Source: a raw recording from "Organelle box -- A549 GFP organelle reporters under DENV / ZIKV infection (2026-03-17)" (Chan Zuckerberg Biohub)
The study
Live A549 human lung adenocarcinoma cells, each well carrying one GFP-tagged organelle marker, were imaged in 3D every 6 h on a spinning-disk confocal in four conditions: two uninfected wells, one Dengue-virus well and one Zika-virus well.

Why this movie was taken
It is one field of many in a systematic collection, not chosen for what it shows. This is an uninfected control, well A5. Left panel: GFP-tagged G3BP1, listed as a marker for stress granules, as a maximum projection that may not span the cells' whole depth; gamma 0.7, fixed contrast, brightest parts may saturate. Right panel: label-free phase of the same field, one plane, reconstructed from brightfield. The scale is 0.353 µm per pixel. There are only 5 frames, at 0, 6, 12, 18 and 24 h after the first frame, so cells can move, divide or detach unseen between frames. No correction for bleaching, drift or focus was added. No nuclear or membrane channel is shown. Fields of one well may overlap and are not independent replicates.

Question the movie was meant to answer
Without virus, how are the G3BP1 signal, cell shape and cell coverage arranged, and what, if anything, changes over 24 h?

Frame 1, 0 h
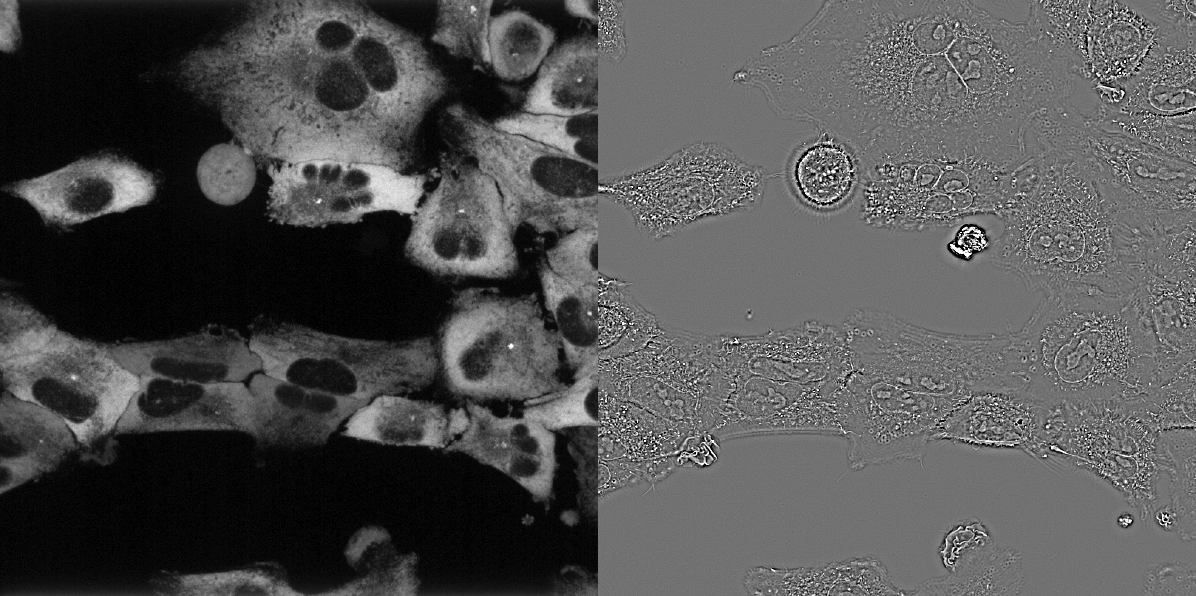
These are A549 lung carcinoma cells carrying GFP-tagged G3BP1, a cytoplasmic RNA-binding protein. In other work, when stress halts translation initiation, mRNAs released from polysomes bind G3BP1 and help it condense into stress granules. Dengue and Zika viruses can interfere with this response, so this uninfected well gives the baseline for G3BP1 distribution and cell health.

At 0 h most G3BP1 is dispersed through the cytoplasm and largely excluded from the nuclei, with no cell showing the many scattered granules of a strong stress response. Several cells hold one or two small bright foci, often near the nucleus; these could be small condensates or reporter aggregates, and G3BP1 signal alone cannot decide. Brightness differs between neighbours, probably through expression level and cell thickness.

The cells are subconfluent, joined into strands and patches around bare substrate. Nuclei are irregular: one very large, spread cell has three, and the cell beneath it has a cluster of small nuclei or lobes, suggesting earlier failed division or chromosome missegregation. The round cell beside them has G3BP1 throughout and no nuclear void, consistent with mitosis after nuclear envelope breakdown, though without a DNA marker a detaching cell remains possible. Compact, refractile bodies with little G3BP1 are probably dead cells or fragments.

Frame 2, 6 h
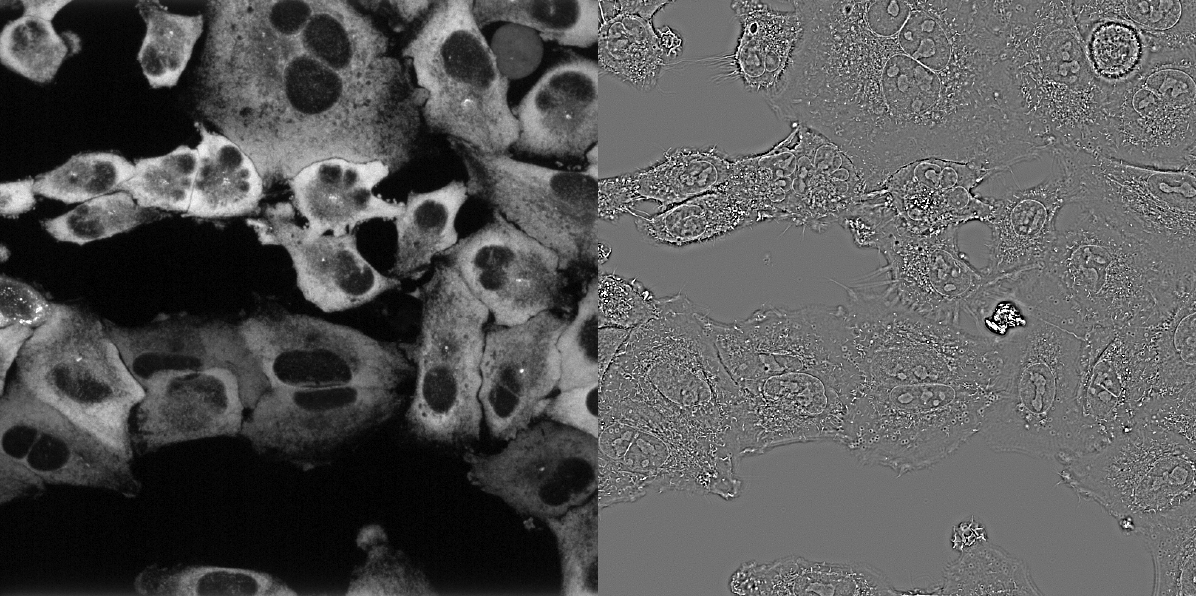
The uninfected cells spread, migrate and probably keep dividing without mounting a broad stress response. The round cell is gone. Where it and one spread cell stood, five bright cells now form a strand reaching the left edge; one division each would give only four, so at least one probably migrated in. Two of them press together along a straight border at the round cell's former position, each with a lobed, fragmented-looking nucleus. They could be its daughters, which would fit chromosome missegregation, but their G3BP1 is about twice as bright as the round cell's, closer to the spread neighbour's, so the lineage is doubtful. Another round cell with G3BP1 throughout, near the upper right, is probably a new mitosis.

The trinucleate giant survives with its three nuclei still separate, and the multilobed cell below it persists too. More cells now bridge the gap beneath them, by migration, division or both.

G3BP1 remains mostly dispersed and excluded from nuclei. Multilobed cells carry small foci in the dimmer zone their nuclei surround, probably near the centrosomes and Golgi, so gathered aggregates are as plausible as condensates. One cell at the left edge shows many bright specks, an isolated exception that resembles a granule response in that cell alone.

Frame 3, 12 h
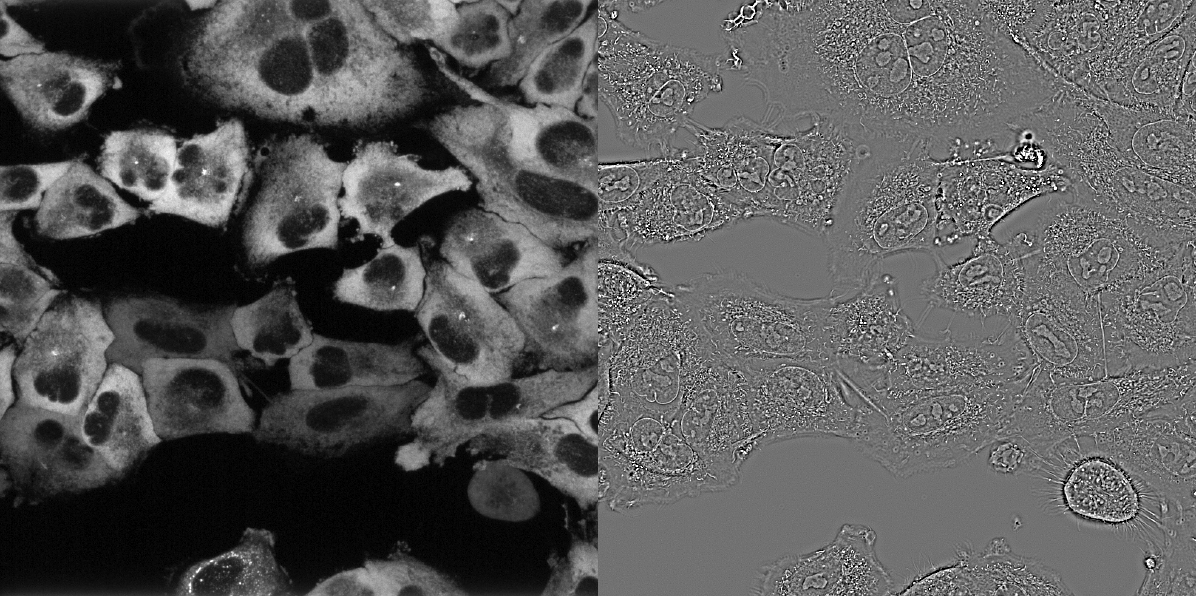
The uninfected layer keeps rearranging and probably dividing, still with no broad stress response. The upper-right round cell is gone and flattened cells occupy its place; it probably divided, but no daughter pair can be assigned. A new round cell at the lower right has uniform G3BP1 and no nuclear void. Fine fibres radiate from it to the substrate, probably retraction fibres, which favours mitotic rounding over detachment.

The trinucleate giant has drawn its G3BP1-rich cell body back from the strand below, but phase shows thin lamella, the giant's or its neighbours', still spanning most of the space between. Its cytoplasm beside the nuclei is brighter while the field as a whole is not, probably because the body thickened as it retracted rather than made more G3BP1. A bright cell below it, with several nucleus-like outlines, is probably the multilobed cell, but its lobes are indistinct. The two bright cells with lobed nuclei remain pressed together, alive but still abnormal.

Many cells again carry one compact cluster of G3BP1 foci beside the nucleus. That recurring placement fits material gathered near the centrosome better than scattered stress granules. The left-edge cell now in the former speckled cell's place has few specks. A different cell, at the lower edge, carries many, another isolated exception that could reflect local stress or aggregation.

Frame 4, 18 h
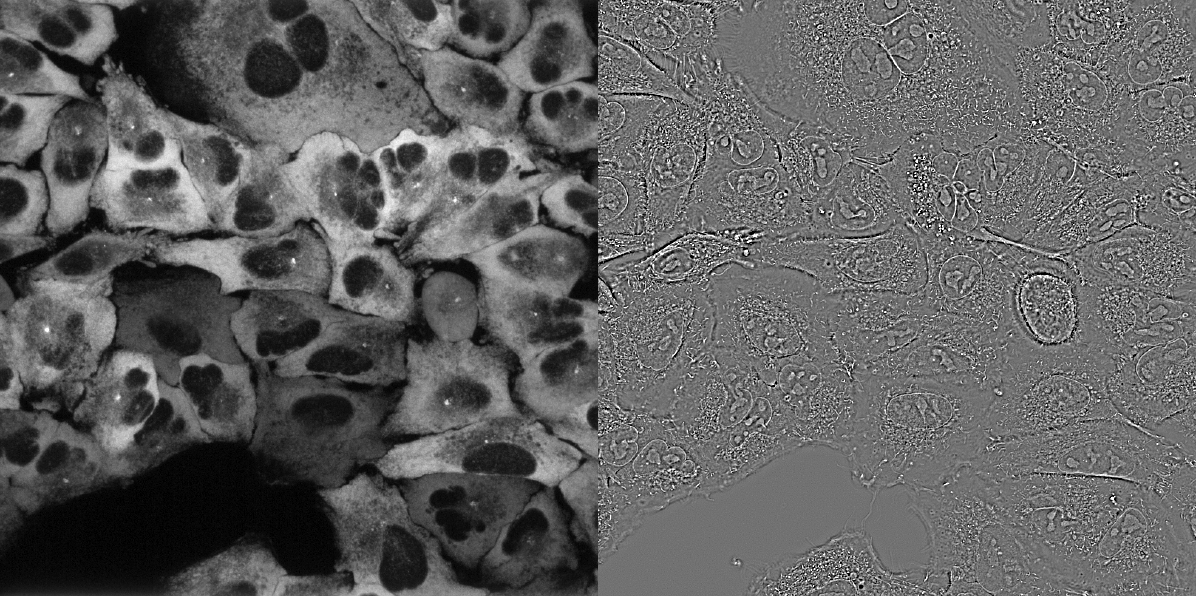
The uninfected cells have closed most of the central gap and now form a nearly continuous sheet over about 94% of the field, with one large bare patch left at the lower left. Spreading, migration and division probably all contributed; six hours is too long to apportion them. The trinucleate giant's cell body spread again, meeting the cells below, and its G3BP1 signal beside the nuclei dimmed. That reversal supports the earlier idea that cell thickness, not new protein, had brightened it. A cell with a cluster of nuclear lobes again lies beneath it, probably the one seen there before.

The lower-right round cell is gone. Two flattened neighbours with similarly dim G3BP1 lie near its place, plausibly its daughters, one with a lobed nucleus. Another round cell without a nuclear void has appeared at centre right, probably in mitosis; it carries one bright G3BP1 focus.

Most cells still show dispersed G3BP1 with one or a few juxtanuclear foci, so crowding has triggered no broad granule response. A cell of similar shape now sits at the speckled cell's place on the lower edge without its many specks. If it is the same cell, they dissolved within six hours, as reversible condensates can, but a replacement by migration remains possible.

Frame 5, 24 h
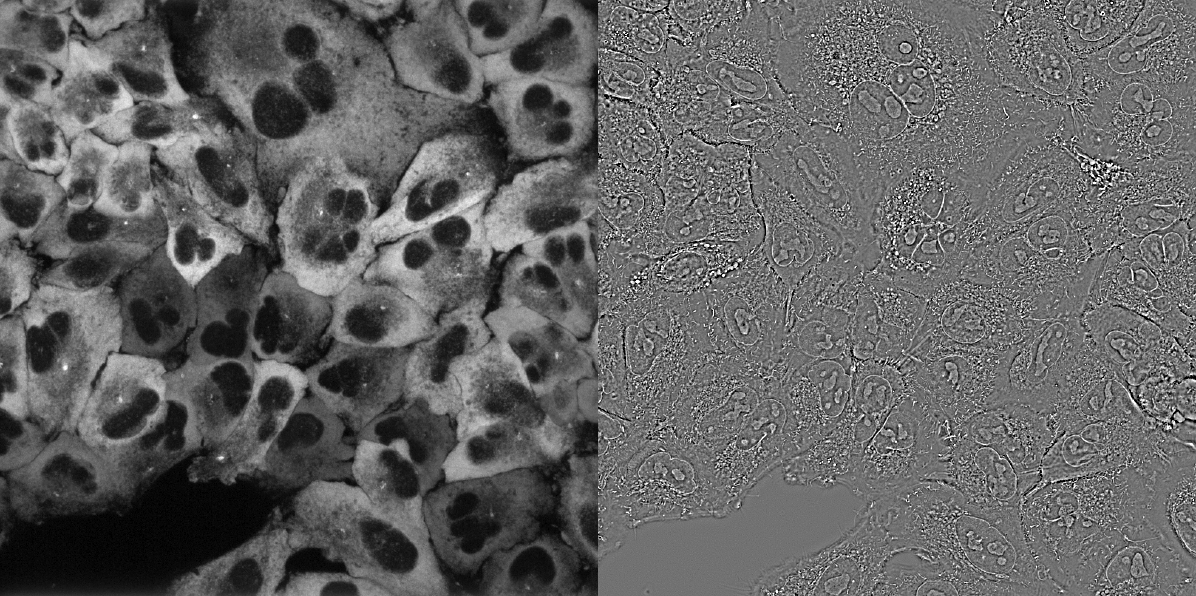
The uninfected cells have packed the sheet more tightly without a broad stress response: G3BP1 stays dispersed and excluded from nuclei, mostly with one or a few juxtanuclear foci. The remaining lower-left gap is narrower, with a ruffled cell margin at its upper edge suggesting active spreading.

Division probably continues. At the right edge two compact, rounded cells press together along a straight border; one has only a faint nuclear void and the other, cut off by the field edge, shows none. They fit daughters just after division, as G3BP1 is excluded again from re-forming nuclei, though lifting or dying cells remain possible. Near the centre, two dim cells with lobed nuclei stand where one dim cell with a smooth oval nucleus lay at 18 h. They are plausibly its daughters, with their lobes fitting chromosome missegregation, although dim neighbours could also have moved in.

The centre-right round cell is gone and flattened cells fill its place, with no daughter pair to assign. It carried a bright focus at 18 h. In other work mitotic cells tend to dissolve cytoplasmic condensates (PMC12187199), so if it was mitotic, the focus was more likely a durable aggregate than a stress granule.

The trinucleate giant remains spread, its nuclei separate. The multilobed cell beneath it still holds a focus among its lobes and is probably the one present from the start, though its match through 12 h is uncertain.

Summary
A549 cells spread, divide and close gaps while G3BP1 stays mainly dispersed in the cytoplasm, where it is available to condense with stalled mRNAs if translation initiation falls. At 0 h the cells form strands and patches over about two thirds of the field. Coverage rises at every step, to about 79, 85, 94 and 96%, leaving one lower-left gap at 24 h. Cell number roughly doubles, from about 29 to 55 including cells cut by the edges, so each cell occupies less area. At least one complete round cell without a nuclear void is evident in each frame from 0 to 18 h and is gone by the next. At 24 h two rounded cells press together at the right edge, one with only a faint nuclear void. These cells are probably in or just past mitosis, though no division was seen directly. The trinucleate giant persists throughout. Its G3BP1-rich body draws back and brightens at 12 h, while thin lamella still spans most of the space below, then spreads and dims by 18 h, consistent with changing thickness. The multilobed cell beneath it probably persists too, though its match through 12 h is uncertain.

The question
The movie answers this partly. All five frames show G3BP1 mostly dispersed and excluded from nuclei, varying in brightness between neighbours and often forming one or a few juxtanuclear foci. Many specks appear only in isolated cells, at 6 and 12 h, and in each case the cell in that place six hours later has few or none. The clear change is coverage and density: separated, often elongated cells become a packed, mostly polygonal sheet, with no broad granule response. About one division per cell could account for the added cells, but six-hour gaps cannot apportion division and entry from outside the field, and brief granules could be missed. G3BP1 alone cannot identify stress granules, and one field cannot represent the well or reveal a virus effect.

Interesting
Multilobed and multiple nuclei recur in all frames. They could reflect failed cytokinesis or chromosome missegregation, or reporter-line or culture effects. I am confident of the shapes, less so of separate nuclei and not of the cause. Frequent imaging with a histone marker, alongside parental and unimaged cells, would test this.

Compact G3BP1 foci recur beside nuclei, and the round cell at 18 h carries one. They may be aggregates gathered near the centrosome rather than stress granules. The many-speck cells look different and may be transient, as reversible condensates would be. I am moderately confident of the placement, but not of the identity. Staining for pericentrin, poly(A) RNA, eIF3 and aggresome markers, with cycloheximide to dissolve stress granules, would separate these.

Rounding persists to the end: the 24 h pair is compact and raised in a crowded sheet, and another uninfected field of this well shows round cells in a complete sheet at 24 h. Crowding has therefore not clearly stopped division, but a few cells per frame cannot show whether it slowed, so confidence is low. EdU or phospho-histone H3 counts across seeding densities and many fields would test it.

